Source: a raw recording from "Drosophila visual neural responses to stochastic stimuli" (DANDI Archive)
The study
The authors image neurons of the motion-detection circuit in the optic lobe of living fruit flies by two-photon microscopy while the flies view visual stimuli. They alter ion channel expression in single cell types to ask how the timing of excitatory and inhibitory inputs sets the speed tuning of motion detection.

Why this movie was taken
It is one recording of many, not chosen for what it shows, and may be uneventful. It comes from a female control fly with no manipulation listed; other flies in the set carry RNAi against the potassium channel slowpoke in Tm3. Axons of Tm3 neurons, excitatory medulla inputs to T4 cells, express GCaMP6f (grey, brighter when calcium rises; 930 nm excitation). One panel. The clip is an excerpt (raw frames 4629-5408 of 11369), with 4 raw frames averaged per movie frame, about 0.31 s apart, for 59.69 s; times assume the stated 13 Hz rate, as the 3 Hz in the series header is taken to be an error. Averaging hides faster changes. Stored frames appear already motion-corrected, so black margins and jumps can occur; bleaching was not corrected. Contrast is fixed within this movie only, with 1 px smoothing. Horizontal stripes or uniform flicker are probably stray stimulus light. The stimulus during the clip, its times and the scale are not recorded.

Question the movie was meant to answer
How does calcium in Tm3 axons of a control fly vary over time during a visual stimulus session, and where in the field?

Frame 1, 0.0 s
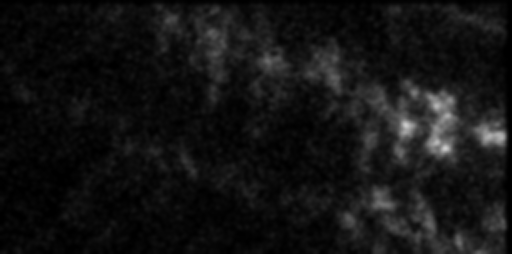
Tm3 neurons belong to the fly's ON motion pathway. Each has dendrites in the outer medulla, spread over several columns, and an axon running to the deep medulla and on to the lobula. From other work, photoreceptors signal through L1, whose glutamate inhibits its targets, so a brightening relieves Tm3 of inhibition and depolarizes it. Calcium then enters its terminals and drives acetylcholine release onto T4 dendrites in layer M10. T4 combines this fast excitation from Tm3 and Mi1 with offset, slower inhibition to become direction selective, so the time course of Tm3 calcium matters for speed tuning. Slowpoke, a calcium-activated potassium channel, is the study's lever on that timing; this control fly shows Tm3 unmanipulated.

GCaMP6f now resolves separate clumps along an arc, with gaps between them. Each is probably terminal branches of one or a few neighbouring Tm3 cells, but not necessarily one column: Tm3 cells are multicolumnar, and their M10 branches do not line up exactly with columns (PMC5435463). A second, fainter set lies across a dark gap, perhaps another layer or the lobula. Signal is strongest in a few arbors at one end and weak elsewhere. These may hold more calcium, but higher expression or better focus would look identical in one frame; only changes over time can separate them.

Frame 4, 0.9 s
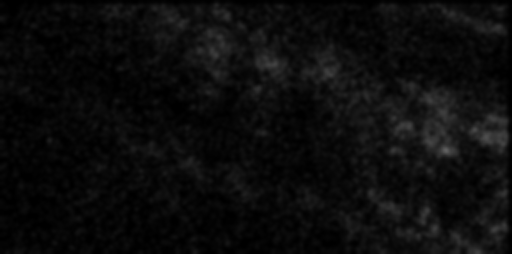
Calcium is falling across the whole imaged Tm3 population, not only in the most active terminals. The outermost arbor stays high for the first 0.3 s while its neighbour already slips; by 0.9 s both have lost more than half of their signal, and farther arbors and the second set lose roughly half of theirs. The end arbors still stand out, at about twice the brightness of the farther ones, so part of the contrast seen at the start may be expression or focus rather than activity.

Excitation has probably ended or adapted over a wide patch of visual space. As Tm3 repolarizes, voltage-gated calcium channels close, and pumps and exchangers clear the terminals; transmitter release onto T4 should fall too. The indicator's own decay, a few hundred milliseconds, sets part of this pace, so the voltage could have fallen faster. A fall shared by every arbor could also come partly from a shift of focal plane, and some arbors do change shape between frames.

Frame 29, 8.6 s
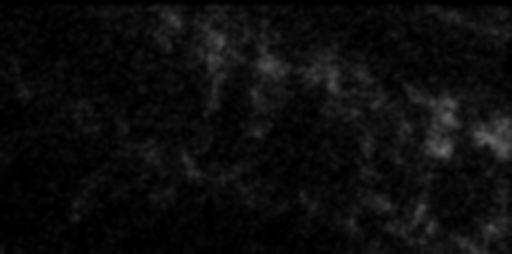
Two groups of Tm3 terminals are active in turn. The end arbors that had faded recover from 1.8 s and peak near 3 s, while arbors farther along stay flat at their lowest level. Then, between 5.8 and 6.5 s, the farther arbors and the facing part of the second set roughly double in brightness together. They stay above rest for about two seconds and are declining by 8.6 s, though not yet back to their quiet level.

The outermost arbor dims from 3.4 to 6.8 s as the distant ones brighten, and the same spots in the second set are sharp at 3.4 and 6.2 s, so a simple focus change explains the exchange poorly. Tm3 cells viewing different parts of space were probably excited at different times; without the stimulus record, a moving feature cannot be told from separately timed stimulation of two regions.

A step completed within two or three frames in many arbors at once suggests a common drive, such as a stimulus starting, and would move acetylcholine release to a different set of T4 cells. Arbor outlines keep changing and thin processes come into view, so brain movement adds to the smaller brightness changes.

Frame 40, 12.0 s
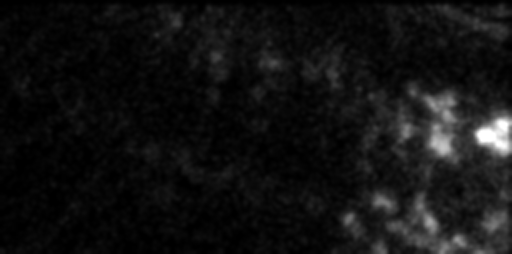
Tm3 terminals at the end of the arc now fire up strongly, just as the columns farther along complete their return to rest. The end arbors had stayed low and fluctuating since about 5 s. One lobe of the outermost arbor brightens sharply by 11.4 s, and by 12.0 s the whole arbor is saturated, with its neighbour also rising. The indicator usually responds to a brief calcium pulse within a few hundred milliseconds, so this longer climb suggests that calcium kept entering, probably under sustained or repeated excitation.

The near part of the second set more than doubles over the same time, and a faint thin process seems to cross the gap, supporting the idea that both sets are output sites of the same Tm3 axons. Farther arbors fade from 9 to 11 s and then stay at their quiet level, so stray light cannot explain the rise, and a focus change alone is unlikely. A patch of columns was therefore probably excited selectively, about ten seconds after the same patch last began to rise. The lobe that led may belong to a different cell.

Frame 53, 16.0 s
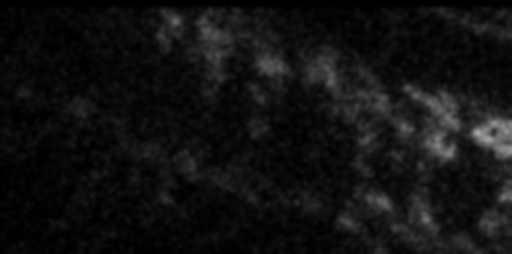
Calcium in the strongly excited Tm3 terminals peaks and then settles to a sustained intermediate level, and in the last 0.3 s activity appears in other columns. The outermost arbor still gains at 12.3 s, loses most of its saturation by 12.6 s, holds until 13.2 s and drops again by 13.5 s. It then stays at about twice its quiet level, almost flat, to 16.0 s, with its neighbour and the near second set also raised. An early peak followed by a plateau lasting over two seconds cannot be indicator decay alone; Tm3 was probably still being driven, at a lower level after adapting, and acetylcholine release onto T4 should continue at a reduced rate.

Arbors farther along, faint until 15.7 s, brighten together with the facing second set at 16.0 s while the end arbors do not, about ten seconds after their previous common rise. One frame cannot exclude a focus shift, but the recurrence favours separately timed excitation.

The outermost arbor alternates between compact and ring-like, too fast for growth, so movement is sampling different slices. Its dark centre is probably unlabelled neurites between Tm3 branches.

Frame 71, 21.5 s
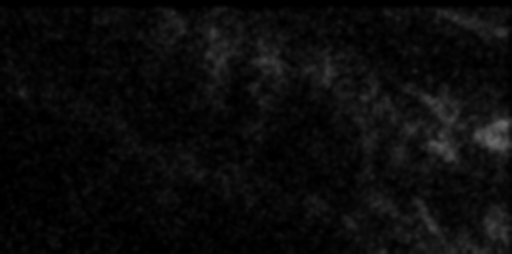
Activity moves to the Tm3 columns farther along the arc, and then a second burst recruits nearly every arbor before all fall quiet. The farther arbors and facing second set peak at 16.3 s, about twice their resting signal, as the outermost arbor drops from its plateau by 17.2 s. After a partial decline to 18.5 s, excitation returns: from 19.1 to 19.4 s the farther arbors, the neighbour arbor and both parts of the second set brighten together, the neighbour to more than double, and a weaker rise follows at 20.3 s. By 21.5 s all have sunk close to rest.

Two or three peaks within five seconds are slow enough for GCaMP6f to follow, so Tm3 was probably excited repeatedly, with acetylcholine released in pulses onto T4 across much of the imaged space. The outermost arbor joins the 19.4 s burst only weakly, so its cells probably see a different region.

The view at 19.4 s is unusually crisp, and focus exaggerates that peak; but the frames on either side are soft and also bright, so a real calcium rise is likely. A slender neurite replaces a clumped arbor in the second set by 21.5 s, so movement adds to the last drop.

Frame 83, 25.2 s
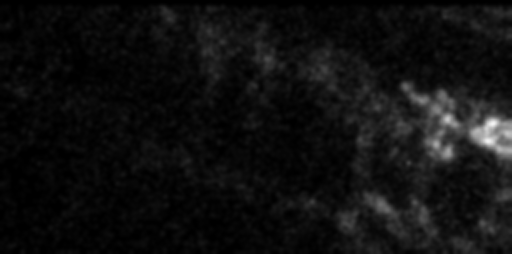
The end-of-arc Tm3 terminals load calcium again, in an uneven climb, while columns farther along stay at rest. The outermost arbor is flat and low to 22.2 s, brightens by 22.8-23.1 s, slips back by 23.7 s, then rises steeply by 24.6 s and stays high. Its neighbour also brightens at 22.8 s and fades, but its second rise is more gradual and is strongest at 25.2 s, when it resolves into bead-like spots, probably varicosities where the axon releases transmitter. Renewed, fluctuating excitation probably reaches these columns, about eleven seconds after their last onset, and would increase acetylcholine release onto T4.

The first step is ambiguous, because clumps replace the slender neurite in the second set at the same time, suggesting that focus had shifted at 21.5 s. The second is more convincing: those clumps keep their outlines from 24.0 to 25.2 s and gain about a third, while the outermost arbor brightens strongly, though its compact-to-ring change shows some movement. The near part of the second set does follow the end arbors, only with a smaller change, as expected if it is an output site of the same cells that is thinner, deeper or partly out of focus.

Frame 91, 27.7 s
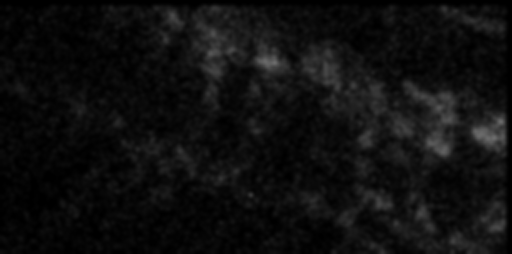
Activity in the Tm3 population passes from the end-of-arc terminals to columns farther along, for the third time. The outermost arbor saturates along one edge at 25.5 s and its neighbour peaks at 25.8 s; both drop by 26.5 s, rebound slightly at 26.8 s, then fade by 27.7 s. The farther arbors and facing second set rise from 26.2 to 26.8 s and stay up at 27.7 s, one forming a distinct bright clump. Uniform bleaching or stray light would not produce opposite changes. Ending or adapting drive at one patch and new excitation at another would, moving acetylcholine release to different T4 cells.

The farther arbors have now switched on near 6.2, 16.0 and 26.5 s, about ten seconds apart. Random brain movement would not keep that interval, so a recurring drive, most likely the stimulus sequence, is the better explanation. Movement still distorts the details: the outermost arbor turns from ring-like to compact as it dims, a black margin cuts into it, and the 26.8 s rebound shared by nearly all arbors is suspect.

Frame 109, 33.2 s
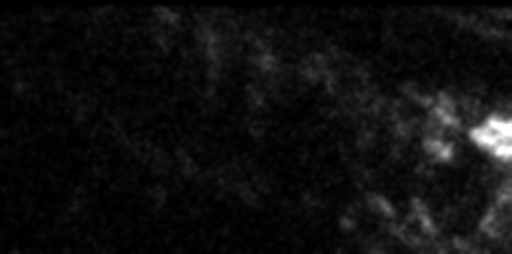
Calcium surges in the outermost Tm3 arbor as the farther columns fall quiet, while its neighbour responds only modestly. The farther arbors stay above rest to 30.8 s and reach it by 31.4 s, when the end arbors are low too. At 32.0 s the outermost arbor and its neighbour brighten together, then by 33.2 s the outermost climbs on to saturation and its neighbour gains only slightly. The neighbour and second-set clumps have similar outlines and brightness at 29.5 and 33.2 s, so the plane is probably close to the same, making focus a poor explanation for the surge. Strong excitation has probably reached very few columns, raising acetylcholine release onto their T4 partners. The blurring of outlines at 31.4 s suggests that movement deepens the dip.

The end arbors have now begun to rise near 1.8, 11.4, 22.8 and 32.0 s, and the farther ones near 6.2, 16.0 and 26.5 s. The two groups therefore take turns, each returning about every ten seconds although peak sizes and shapes vary. Recordings from other control flies in this set also cycle about every ten seconds, so the rhythm is probably imposed by the stimulus rather than generated by Tm3.

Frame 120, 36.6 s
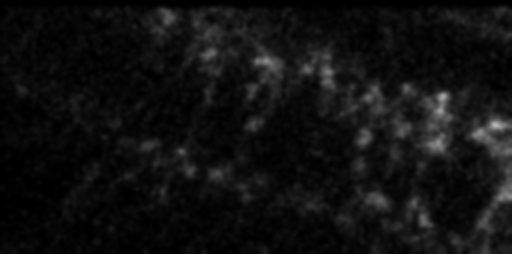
Calcium falls in the outermost Tm3 arbor to a sustained plateau, and excitation then probably reaches the farther columns again. The arbor loses its saturation quickly, falling most between 33.2 and 34.5 s, then stays almost level, at nearly twice its quiet brightness, to 36.3 s. That plateau outlasts GCaMP6f's usual decay, so calcium entry probably continues under weaker or adapted drive, as it did after the 12 s peak. Acetylcholine release onto its T4 partners should fall but not stop.

Arbors along the rest of the arc stay faint until 36.0 s, then brighten at 36.3 and 36.6 s, resolving into beaded clumps, joined by distant clumps of the second set. Sharper focus contributes at 36.6 s. However, the farther arbors are already up in the softer view at 36.3 s, and the outermost arbor and many spots have nearly the same outlines at 35.4 and 36.6 s, so a real, broad calcium rise is likely. It comes about ten seconds after the last one, as the alternation predicts.

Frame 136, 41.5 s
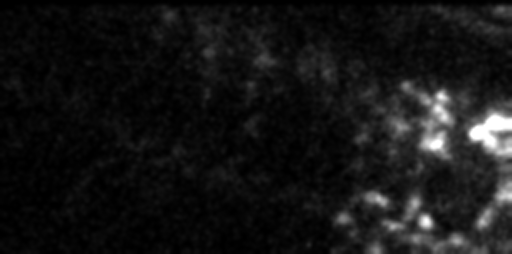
Tm3 terminals at the end of the arc surge together after about four seconds of mostly low calcium, and this time a whole patch of columns joins. Between 40.9 and 41.5 s the outermost arbor saturates, its neighbour lights up as beads, and the nearby second-set clumps and an oblique process between the sets brighten too. Strong shared excitation has probably opened calcium channels across this patch, raising acetylcholine release onto its T4 partners. The surge begins about ten seconds after the last end-of-arc onset.

Sharper focus contributes, but the outermost arbor, the process and the second-set spots have similar outlines at 39.1 s and were much dimmer, so most of the rise is probably calcium. Farther arbors stay faint, ruling out stray light.

The farther columns had held raised calcium from 36.3 s to about 40.3 s, with further peaks near 38.2 and 40.0 s, and reached rest only at 41.2 s as the end patch took off. Their drive was therefore sustained or repeated for over four seconds, and the two groups exchange activity almost without a gap.

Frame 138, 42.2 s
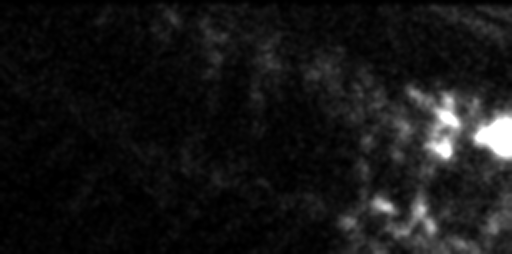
Calcium stays high in the end-of-arc Tm3 terminals and probably still climbs, so the excitation that recruited this patch seems to outlast a brief pulse. The outermost arbor's saturated rim fills in until the whole arbor is saturated at 42.2 s, while its neighbour's beads give way to two intense spots. If these are varicosities, acetylcholine release onto T4 should remain strong. Farther arbors stay faint, so the drive remains local.

Movement explains part of this. The oblique process between the sets fades sharply by 41.8 s, faster than GCaMP6f would normally allow, and a branched neurite replaces a round bead in the second set. A shifted plane could therefore also fill the outermost arbor's dark centre, and saturation hides how far calcium rises. The process's brightening at 41.5 s is now weaker evidence for shared excitation.

The branched neurite points a faint strand toward the neighbour arbor, consistent with one axon supplying both sets, though I cannot trace it continuously.

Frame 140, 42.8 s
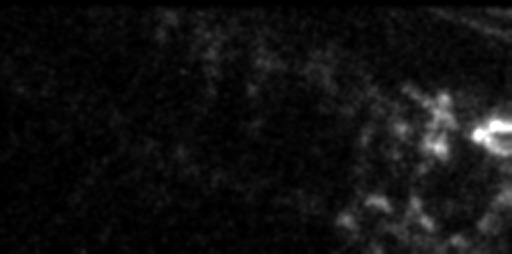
Calcium begins to fall across the end-of-arc Tm3 terminals, so the shared excitation of this patch has probably weakened, ended or adapted. The fall is staggered. The neighbour's two saturated spots shrink and the nearby second-set clumps lose about a third of their signal by 42.5 s, when the outermost arbor's dark centre also reopens; the outermost arbor as a whole and the neighbour's slanting branch dim mainly between 42.5 and 42.8 s. The outermost rim remains saturated along one side and at its tip, so those branches still hold much calcium, and acetylcholine release onto T4 is probably declining there rather than stopped.

The second set's branched neurite blurs at 42.5 s, then regains nearly its 42.2 s outline by 42.8 s, clearly dimmer. That suggests similar planes at the two ends and a real calcium fall, with movement disturbing the moment between and perhaps exaggerating the stagger. The centre's abrupt reopening could likewise be partly a different slice, and saturation hides how early the outermost arbor began to fall.

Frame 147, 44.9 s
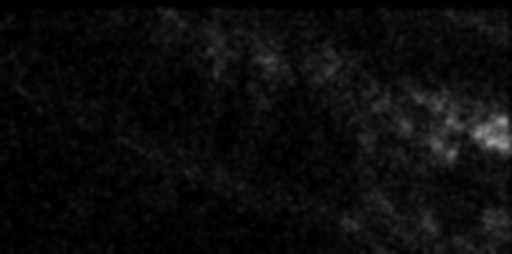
Calcium drains from the whole end-of-arc patch of Tm3 terminals over about two seconds, confirming that the shared excitation has ended or is waning. The outermost arbor is still saturated in places at 43.1 s, then dims steadily, with another clear step at 44.9 s. Its neighbour and the second-set clumps fade over the same period, so both output sites are winding down and acetylcholine release onto the matching T4 cells is probably falling.

The neighbour's slanting branch and lower lobe remain recognizable from 43.1 to 44.6 s while losing brightness, so most of its decline is probably calcium rather than focus. Farther arbors stay faint but hold their level, which argues against general signal loss. As after the 33 s surge, the decline outlasts GCaMP6f's usual decay, consistent with tapering drive or slow clearance from heavily loaded terminals. The last step is less secure: outlines blur and the outermost arbor changes shape, so movement probably adds to it.

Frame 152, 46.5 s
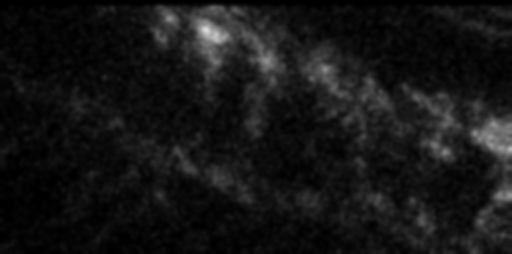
Calcium rises in the Tm3 terminals farther along the arc, as excitation probably reaches many columns away from the patch that has just been winding down. The tissue flips between two recurring views: sharp at 45.2 and 45.8 s, softer in the other frames, so only like views can be compared. Across the softer ones, the farther arbors brighten slightly by 45.5 s, clearly by 46.2 s and further by 46.5 s, while the outermost arbor and its neighbour change much less. Focus alone explains that steady, selective climb poorly. The second set brightens along with them, and processes extend from the arc toward it, consistent with the same axons loading both output sites and releasing more acetylcholine onto different T4 cells.

In the sharp views, the outermost arbor still has saturated branches, so I overstated its decline at 44.9 s; that last step was probably largely a change of plane. Some earlier abrupt compact-to-ring changes may have been the same.

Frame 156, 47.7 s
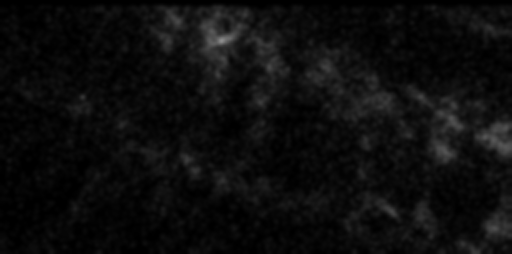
Calcium falls in the Tm3 terminals farther along the arc after a strong peak, but does not return to rest. They remain bright at 46.8 s, weaken by 47.1 s and have lost about half of their signal by 47.7 s, a pace slow enough for GCaMP6f's own decay to shape it. They are still clearly above the level they held before 46 s, so excitation has probably adapted or weakened rather than stopped. The strongest of them shows a similar ring with a bright lower rim at 46.8 and 47.7 s and is clearly dimmer at the later time, so a real calcium fall is likely. The part of the second set facing these arbors fades alongside, consistent with both output sites releasing less acetylcholine onto T4.

The outermost arbor also falls, leaving the plateau it held until the farther columns switched on, as it did after 16.3 and 36.3 s. Its neighbour holds until 47.1 s, then loses about a third by 47.7 s. Since every arbor is dim in that last frame, and sharp neurites seen at 47.4 s vanish with it, movement probably exaggerates the final step.

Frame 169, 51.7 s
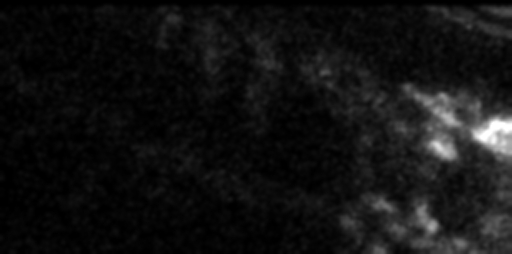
Calcium surges again in the end-of-arc Tm3 terminals after several seconds at a low level, about ten seconds after their last onset. Between 51.1 and 51.7 s the outermost arbor goes from modest to saturated, and its neighbour's slanting branch and lower lobe more than double, as do facing second-set clumps. The neighbour and a beaded second-set clump had similar outlines at 50.5 s but were much dimmer, so focus is a poor explanation. Renewed local excitation has probably reached this patch, raising acetylcholine release onto its T4 partners. Farther arbors stay faint, which rules out stray light. A second-set clump at the edge also brightens, by about two thirds, so the surge reaches it more weakly.

Before this, columns in mid-arc brighten again to 48.6-48.9 s and, with the farther arbors, decline slowly until they reach rest by 51.1 s. Their raised calcium therefore lasted about five seconds from the 46.2 s step, and the end patch took over as it ended.

At 49.8 s a sharper view shows a thin strand running from the neighbour arbor almost to the second set, the best support so far for one axon supplying both.

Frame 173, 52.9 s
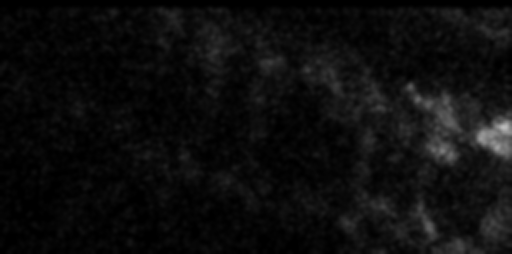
Calcium drains from the end-of-arc Tm3 terminals within about a second of their surge, so the local excitation has probably weakened or adapted, and acetylcholine release onto the matching T4 cells should be falling. The outermost arbor still has saturated spots at 52.0 s, then dims in steps to a moderate level by 52.9 s, still well above its quiet state. Its neighbour's lower lobe weakens by 52.3 s and its slanting branch by 52.6 s; focus could explain that small difference. The edge clump of the second set fades back over the same second, with the other clumps facing this patch. Farther arbors stay at rest throughout, which argues against general signal loss. GCaMP6f's own decay probably shapes much of this pace, so the drive may have dropped earlier.

Movement still contributes: a slender neurite replaces a beaded second-set clump by 52.9 s, so that clump's fading is insecure. At 52.6 s faint strands span much of the gap from the neighbour and an adjacent arbor, further supporting axons that supply both sets.

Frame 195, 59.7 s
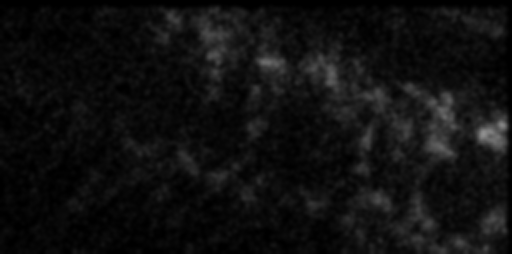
Activity moves along the Tm3 population once more: excitation lingers in the end-of-arc terminals, then weakens as columns farther along load calcium. The outermost arbor is bright again at 53.5 s, the neighbour's beads peak at 54.5 s and a bright rim remains at 55.1 s, so their drive had not fully ended at 52.9 s. Both then fade, while the farther arbors step up at 56.3 s and reach a peak at 57.8 s, probably shifting acetylcholine release to different T4 cells.

The views at 57.5 and 59.7 s share many outlines, yet the outermost arbor is brighter at the later time and the farther arbors dimmer, which focus or bleaching alone explains poorly. The near-disappearance of the end arbors at 58.5 s is less secure, because the tissue blurs.

By 59.7 s a thin curved process almost links the neighbour's lower lobe to the second set, strengthening the case for shared axons. This is the sixth rise of the farther columns. Over the minute the two groups took turns, each returning about every ten seconds, with peaks of very different size. Tm3 was therefore probably following a repeating stimulus sequence, though the stimulus itself remains unknown.

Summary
Tm3 neurons carry brightening signals from the outer medulla to deeper layers, where, from other work, their acetylcholine excites T4 cells. Depolarization opens calcium channels in their terminals, so GCaMP6f reports excitation, smoothed by its own decay. Over this minute two groups of terminals took turns. Arbors at one end of an arc, with the facing part of a fainter second set, began to rise near 1.8, 11.4, 22.8, 32.0, 41.2 and 51.4 s. Arbors farther along, with their facing part of the second set, stepped up near 6.2, 16.0, 26.5, 36.3, 46.2 and 56.3 s. Each group therefore returned about every ten seconds, roughly half a cycle apart, shifting transmitter release between T4 cells. Some bursts broke the pattern: near 19.4 s almost every arbor except the outermost brightened strongly together. Resting levels stayed constant, so bleaching was small. Brain movement changed the sampled plane, so some abrupt changes are not calcium.

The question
Largely answered for timing and place. Calcium in these control Tm3 axons alternated between two neighbouring regions, each raised for about four to five seconds per ten-second cycle. The outermost arbor often peaked within a second or so and then held a lower plateau until the farther columns switched on, after which it fell within about a second. The farther arbors usually stepped up within a frame or two, had one or more further peaks, and were flat at rest in between. Peak heights varied widely from cycle to cycle. Other recordings in the set, three controls and one slowpoke knockdown, share the ten-second period, so it is probably set by the stimulus. Focus shifts, saturation and averaging still make amplitudes and fast kinetics unreliable, so no comparison of kinetics with slowpoke knockdown is possible from this clip.

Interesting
First, the two regions are nearly half a cycle apart, with a sharp border along the arc. The three other control recordings show the rhythm with only one main phase each. The farther columns, flat between active periods, may see the stimulus directly; the end columns may see a different part of the display, or rise when the stimulus stops or releases them from surround inhibition. I am confident about the alternation, unsure of its cause; the stimulus record with receptive-field mapping would decide.

Second, thin processes nearly bridge the two sets (49.8, 52.6, 59.7 s), and each part of the second set follows the arbors facing it, with the same phase and the same border. Even a faint strand in the gap follows the neighbour arbor and not the farther ones. Tm3 axons probably supply both output sites with the same signal. I am fairly sure; sparse labelling with volumetric imaging would test it.

Third, the outermost arbor held plateaus (13.5-16, 34.5-36.3 s) after its peaks, longer than GCaMP6f decay. Drive may adapt incompletely, or clearance may be slow after heavy loading. The rapid falls when the farther columns switch on favour continued drive. My confidence is moderate because of movement; simultaneous voltage and calcium imaging with a calcium-insensitive fluorophore would help.

